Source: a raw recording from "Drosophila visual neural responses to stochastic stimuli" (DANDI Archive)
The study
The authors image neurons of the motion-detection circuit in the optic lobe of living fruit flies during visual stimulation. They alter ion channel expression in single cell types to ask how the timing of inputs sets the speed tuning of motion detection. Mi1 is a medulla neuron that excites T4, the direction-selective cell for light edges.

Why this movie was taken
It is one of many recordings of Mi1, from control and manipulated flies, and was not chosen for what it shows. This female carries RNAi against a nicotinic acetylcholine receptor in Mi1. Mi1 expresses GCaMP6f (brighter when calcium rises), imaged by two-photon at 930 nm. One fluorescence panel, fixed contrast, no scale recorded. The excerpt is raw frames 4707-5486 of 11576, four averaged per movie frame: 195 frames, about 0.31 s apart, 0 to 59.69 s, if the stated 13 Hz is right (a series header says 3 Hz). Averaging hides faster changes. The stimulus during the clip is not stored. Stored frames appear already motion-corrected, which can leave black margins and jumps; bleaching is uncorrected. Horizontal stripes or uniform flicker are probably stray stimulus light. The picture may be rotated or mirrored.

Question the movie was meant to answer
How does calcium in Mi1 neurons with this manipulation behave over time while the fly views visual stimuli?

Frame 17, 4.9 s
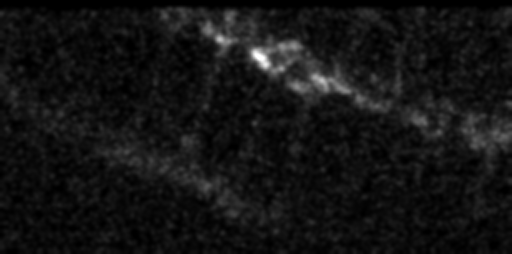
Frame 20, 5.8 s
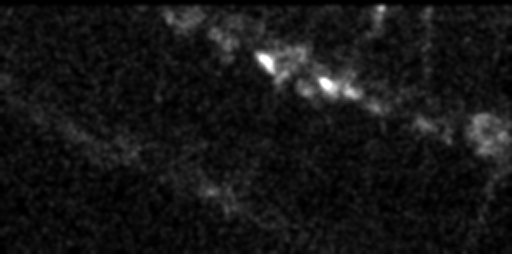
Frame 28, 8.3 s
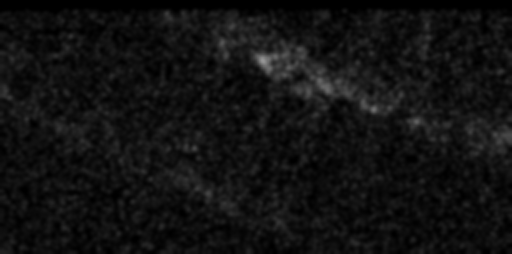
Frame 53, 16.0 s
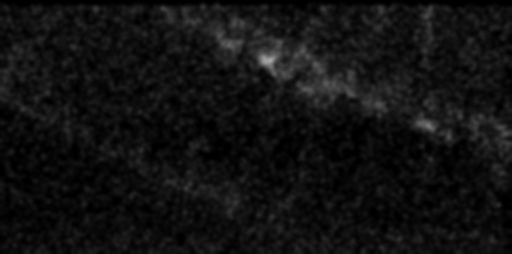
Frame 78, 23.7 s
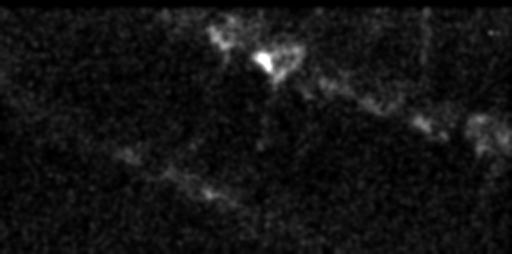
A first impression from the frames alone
Noted brief tissue shifts all fall inside stimulus epochs. Seen: shifts that change the outer-neurite course or bring axons into view occur near 4.9-5.5, 15.1-15.7, 26.2-26.8, 34.5, 36.6-37.2, 47.1 and 55.1-55.7 s, about 1-3.5 s after epoch onsets near 3.4, 13.5, 23.4, 33.4, 43.7 and 53.5 s. No comparable shift was noted in the steady intervals, although a wider correction margin at 8.3 s records another movement near an epoch end. Inference: the fly may move its head, brain or proboscis in response to the stimulus. That would be a stimulus-locked artefact and perhaps also a change in behavioural state. Established: locomotor state and octopamine have been reported to alter ON-pathway neurons including Mi1.

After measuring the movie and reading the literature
Brain shifts also happen between stimuli
In one minute of imaging, the fly's brain flicked briefly into a slightly different view eleven times, seven while the visual stimulus was on and four while the screen was steady, so the movements are not confined to stimulation, although too few were seen to say whether stimulation makes them more frequent.

What could not be tested comes first. Stimulus times, correction offsets and behaviour are not stored, the clip is 780 of 11,576 raw frames, and the source paper could not be read. Cause is therefore open, and the claims below concern one fly for one minute.

The first reader saw brief jumps in the tissue and reported that all fall inside stimulus epochs. The jumps are real: at all seven listed times the outer neurite moves by about 4-14 pixels, different axon segments appear, and the former view returns. Shifts differ between parts of the field, so a tilt or small focus change is likely, but this is inference. Stray light marks epochs of about 4.7 s every 10 s.

The timing claim is wrong as stated: 4 of 11 events lie in steady intervals, near 0.6, 8.9, 10.8 and 19.1 s. With clean flanking frames they match the in-epoch displaced view at 0.34, 0.22, 0.22 and 0.32, while 65 quiet steady triplets reach at most 0.047. One quiet in-epoch moment at 7.1 s, perhaps a weak event, scores 0.236, above two of the four; and the match is weaker in the left of the field. The 0.6 and 19.1 s events are strong, 8.9 s is good because the neurite also moves, and 10.8 s is weakest. One strong steady event is enough to refute 'all'.

Whether stimulation raises the rate is unresolved. Seven in, four out is not significant (binomial p 0.55, interval shuffle 0.20), but power for a twofold increase is only 0.25, stricter thresholds give 7/2 and 6/2, and all five events after 20 s are in epochs. My circular-shift tests failed a positive control and are set aside.

The early steady events are the dimmest (56-64 against 88-167), which probably explains why they were missed by eye. After 20 s steady frames are nearly as bright as epochs (89 against 97), so their absence there is not a visibility effect.

In 0 of 5 other movies do comparable shifts recur with every epoch, and injected ones are readily counted. Four of these flies hardly move, so they say little about locking.

Processing: averaging four frames can blend views and shorten or hide movements, and in-plane correction can add translations. Neither would produce the same altered neurite course repeatedly for up to three averaged frames. Excerpting could distort the seven-to-four ratio.

Brain and depth motion is a known nuisance in fly imaging (PMC9651947). This is ordinary residual motion, not confined to stimulation; a raised rate remains possible.

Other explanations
1) Stimulation raises the rate of movement without being required (about 0.33). For: 7 versus 4, 7/2 at stricter threshold, 5 of 5 after 20 s. Against: no count test is significant, latencies spread over 1.3-3.7 s, no epoch-by-epoch shifts in 5 other movies. A two- or threefold increase cannot be excluded.
2) Strictly stimulus-locked (under 0.03). Against: four steady events, two strong.
3) Calcium change alone (under 0.03). Against: the outer neurite seen throughout itself moves 4-14 px and returns. Calcium does affect which axons are visible.
4) Error of the stored motion correction as main cause (about 0.04). Against: course and segments change, not only position. The stored correction offsets are not available, so it may contribute a few px.
5) Behavioural state acting on Mi1: untested; no behaviour record.

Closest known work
Nearest: PMC9651947 (passages opened), head-fixed fly visual-system two-photon imaging. Same: brain motion or slight changes in imaging depth alter what is imaged; a red structural channel is used to correct and check. Differs: optic glomeruli in the central brain, and no test against stimulus epochs in the passages read. What is left as new is only the count for this clip (7 in, 4 out).
PMC9605690 (passages opened): tethered flies; translation and deformation corrected by optic flow on a red channel. Differs: descending-neuron axons imaged in the thoracic/cervical connective, behaviour recorded.
PMC10103069 (passages opened): muscles attached near retina and part of the optic lobes move the retina, tracking visual motion and making saccades on stationary scenes. A possible source; not shown to move the medulla.
PMC12214772 (passages opened): larval brain translation, rotation and deformation confound fluorescence. Differs: freely moving larva.
PMC13211874 (passages opened): Mi1 calcium imaging with aligned images; no such shifts in the passages read.
State effects on ON-pathway neurons, which the first reader calls established, were not found by my searches and remain unchecked.

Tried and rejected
Circular-shift tests, including the main-movie values (score 0.15, neurite 0.20, displacement 0.21): rejected as evidence, because in five movies the displacement version did not reach significance even with an injected shift in every epoch. First difference-image test: flanks of neighbouring events overlapped, giving a false -0.31 between the 8.9 and 10.8 s events; repeated with clean flanks (0.26). Top-margin width: drifts 1-9 px in both states and does not mark events. Correlation with a running median: follows signal-to-noise. Displacement over 1.5 px in the main movie: 28 in, 27 out, but includes low-signal jitter. Plain count of frames with score above zero: 36 in, 14 out, and above 0.04: 17 in, 9 out; frames within an event are not independent, so events were counted. The average picture of steady events was selected on the score and is only illustrative. One script failed on a library argument. Three last searches were refused for quota, so heartbeat, abdominal pumping and photoreceptor movement were not searched.

